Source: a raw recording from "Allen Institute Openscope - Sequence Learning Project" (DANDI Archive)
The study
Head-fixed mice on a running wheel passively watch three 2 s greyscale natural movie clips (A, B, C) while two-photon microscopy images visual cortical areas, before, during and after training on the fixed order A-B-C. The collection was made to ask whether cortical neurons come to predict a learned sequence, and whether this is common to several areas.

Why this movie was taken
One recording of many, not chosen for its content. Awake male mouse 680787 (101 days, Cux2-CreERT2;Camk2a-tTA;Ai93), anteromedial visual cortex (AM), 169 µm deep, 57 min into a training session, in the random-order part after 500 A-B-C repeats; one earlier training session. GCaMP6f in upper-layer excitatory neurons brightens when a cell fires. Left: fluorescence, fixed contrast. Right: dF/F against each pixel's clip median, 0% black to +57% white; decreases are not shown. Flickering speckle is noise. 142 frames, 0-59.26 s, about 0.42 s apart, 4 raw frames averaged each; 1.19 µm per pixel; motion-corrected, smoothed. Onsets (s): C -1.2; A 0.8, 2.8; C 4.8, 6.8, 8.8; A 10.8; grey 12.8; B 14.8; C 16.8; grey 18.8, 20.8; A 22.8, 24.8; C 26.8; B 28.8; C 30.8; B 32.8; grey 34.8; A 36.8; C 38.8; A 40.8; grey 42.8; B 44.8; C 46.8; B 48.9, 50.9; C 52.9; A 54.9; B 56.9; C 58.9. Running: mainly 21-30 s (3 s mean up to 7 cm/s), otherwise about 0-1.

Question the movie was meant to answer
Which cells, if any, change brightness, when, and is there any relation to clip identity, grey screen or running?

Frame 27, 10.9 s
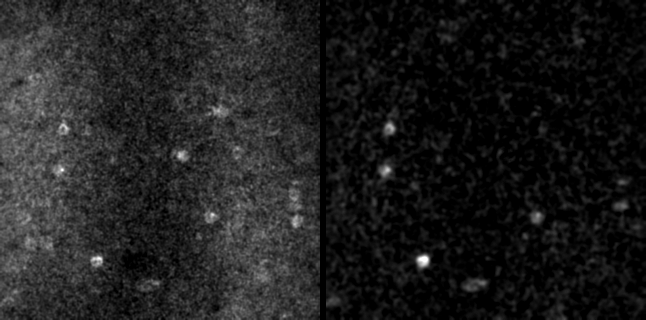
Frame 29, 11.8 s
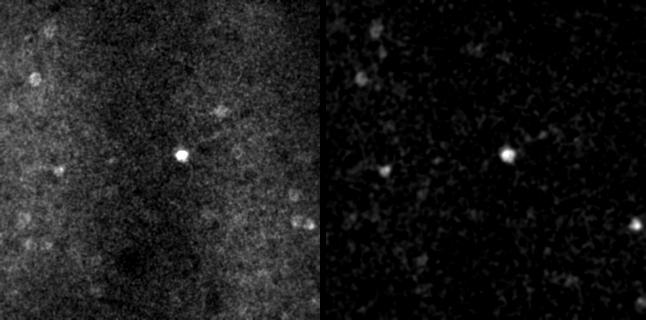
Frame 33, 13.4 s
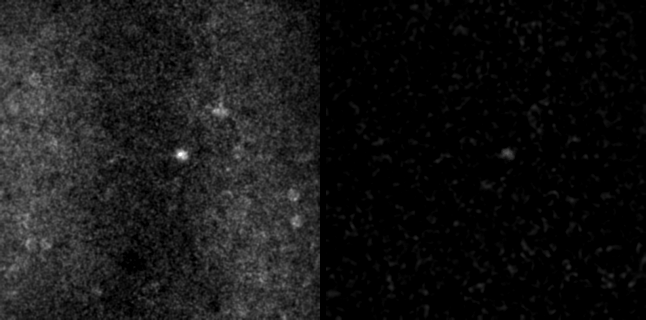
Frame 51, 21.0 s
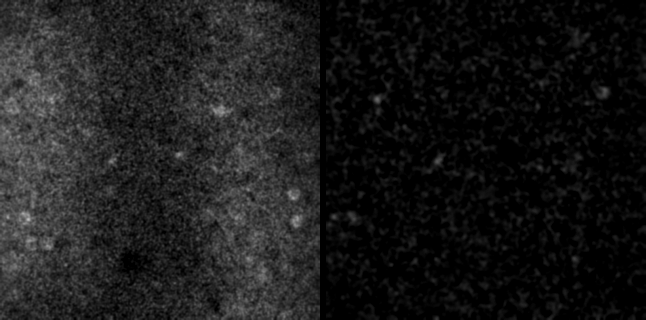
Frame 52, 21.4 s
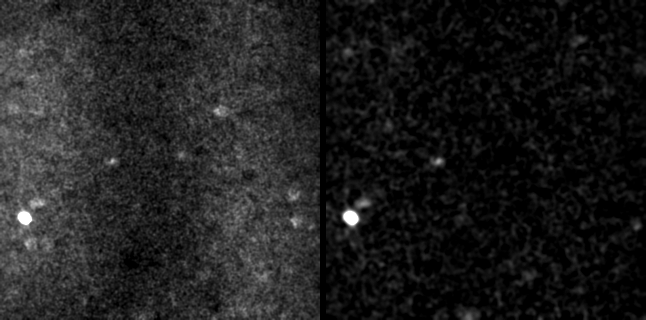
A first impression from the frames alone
The same group of AM neurons reappears in two active epochs, while the epoch between them uses mostly different cells. Seen: the two left-side somata lit at 10.9 s are lit at the same positions at 25.2 s, with the lower one strong soon after an A onset both times. The lower-left ring cell active at 10.1 s fires again at 21.4 and 26.5 s. An upper-left cell is lit at 11.8 and 25.2 s. The right-margin and band-edge cells join both epochs, and the late-A cell appears near the end of each (12.6 and 26.5 s). In the sampled frame of the intervening epoch (16.8 s, B into C, at rest), the active positions left of the band are mostly different. The notes treat these as scattered events. Inference: they may be one recurring assembly, recruited by A, by wheel movement (about 1 cm/s at 9-12 s, more at 21-30 s), or by both. This minute confounds the two. The lower-left cell fires before A in both epochs, which favours movement or arousal for that cell.

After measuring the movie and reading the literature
Shared cells recur, but not shown as one team
Nine of 31 measured spots in a mouse visual area were active in both of two lively spells, but the cells did not fire together on two later resting days, and the evidence suggests a mix of movement or alertness and a film clip rather than one fixed team.

The count holds, but the grouping is weaker than it looks. Of 31 active spots, 14 were active at 9-13 s and 12 at 21-30 s; nine were shared, while the interval between shared two with either. All nine keep their position to under a pixel. Shifting each trace in time almost never gives such overlap. But once the number active in each epoch is allowed for, identity overlap ranges from p=0.02 to 0.14 with threshold. What is firm is that many cells were active in the same two periods; a specific membership is not firm.

The display could not have created it: traces come from the fluorescence panel, lateral shift stayed within 0.4 px and no frame repeats. Averaging four raw frames limits timing to about 0.4 s, the left pair's 10.9 s onset is too close to A at 10.8 s to assign, and running is known only in 3 s bins. The one-minute excerpt supplies the main limit: two epochs, chosen after viewing. Spots were also chosen for being active. The background matched rest slightly less well in both epochs, so a small focus change remains possible.

What drives the cells? Leaving out the band-edge neuron, eight members had onsets in 4 of 40 cell-slots with A at rest, 15 of 24 with A during movement, 8 of 32 with other stimuli during movement, and 5 of 136 with others at rest. A alone is not enough. Movement alone is not enough for most either, which raises the rival that movement amplifies A. Yet A occurred mid-bout, only three times. Four of nine began on grey before A, which A cannot explain.

The mouse's next two sessions were at rest. No more than 2 of 7 and 3 of 9 members were active within any 4 s. This does not test movement. One member separates clearly: the late-A cell fired late in A at rest here, and in 3 of 6 A presentations and 0 of 23 others two days later, but in 0 of 4 on the day between. The left-lower cell gave a weaker sign (2 of 6, p=0.045). Firing order did not repeat between epochs.

I favour a mixture of movement or arousal and clip drive (about 55%), with gated A responses next (25%) and a unitary assembly unlikely (8%). The cause is inferred; the counts and late-A locking are seen. V1 movies from two other mice showed no general link to speed.

No source result or paper was found. Running-tuned subsets including AM are known (PMC8967903), as are recurring ensembles, fidget-driven recruitment and movie responses of unstable gain. Only the example is new.

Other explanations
1) Clip A amplified or gated by movement/arousal: about 25% (raised). For: A moving 15/24 onsets vs A rest 4/40 and non-A moving 8/32; left lower 2/3 vs 0/5 and 0/4, left upper 3/3 vs 0/5 and 1/4. Against: only 3 A-moving and 4 non-A-moving slots, A fell in the middle of bouts when speed was highest, ring (1/3 vs 2/4) and small lower-left (3/3 vs 3/4) cells do not need A, and some onsets precede A.
2) One true recurring assembly: about 8%. For: shift tests of overlap. Against: no repeated onset order, graded similarity p=0.19, members fire alone, no co-firing on 2/2 resting days (state differs, so not decisive).
3) Chance overlap among active cells in two generally active periods: about 9%. For: hypergeometric p up to 0.14. Against: time-shift tests.
4) Focus or lateral movement exposing cells: about 3%. For: slightly lower background match in both epochs; right-margin cell not visible on resting days. Against: <=0.4 px shift, centroids stable, cells start and stop at different times within an epoch.
5) Band-edge neuron crosstalk: possible contribution to the dendrite spot; it starts at 21.0 s, 2.5 s before the neuron. Does not explain the other cells.

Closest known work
Nearest: PMC8967903 (passages opened). Allen two-photon data including Cux2 layer 2/3 and AM; every area has cells positively and negatively correlated with running, with AM net negative during stimuli. Same: running-linked subsets in AM. Differs: many sessions and mice that run a lot; here a net rise in one minute, against its mean.
PMC8376248 (passages opened): layer 2/3 ensembles recur, about half over weeks; locomotion correlations plotted. Differs: formal ensembles; here none was shown on other days.
PMC9512619 (passages opened): fidgets in passive mice engage active, phasic and depressed cells across V1, LM, AL, PM. Possible account of 9-12 s; AM not included and fidgets not scored here.
PMC8397750 (passages opened): V1 movie responses are fixed in time, unstable in gain across weeks, as the late-A cell is.
PMC12796763 (abstract only): locomotion selectively enhances visual speed encoding in medial higher areas; close to the gating rival.
Left as new: only the example, in AM of one trained mouse; no new principle.

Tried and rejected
- Single assembly: not supported, though not excluded.
- A alone: left lower, left upper, ring, right margin and dendrite spot 0/5 at rest in this clip. The small lower-left cell, 0/5 in a check, has one onset at 55.1 s (1/5) when the window starts earlier, so my earlier 'six cells' is now five.
- Slot activity of a check (2-3 of 4 non-A moving slots) was inflated by decay; onset counts replace it and strengthen the gating rival.
- Neighbouring-cell mismatch: rejected.
- General running rule: V1 r=0.07 and -0.18; 4 and 2 single cells did exceed their shift maxima of 3 and 1. Running stretches 18-33 and 48-60 s in rec_16015218 share 11 of 73 spots (47 and 19 active; about 12 expected).
- Ring cell as A-locked: p=0.40.

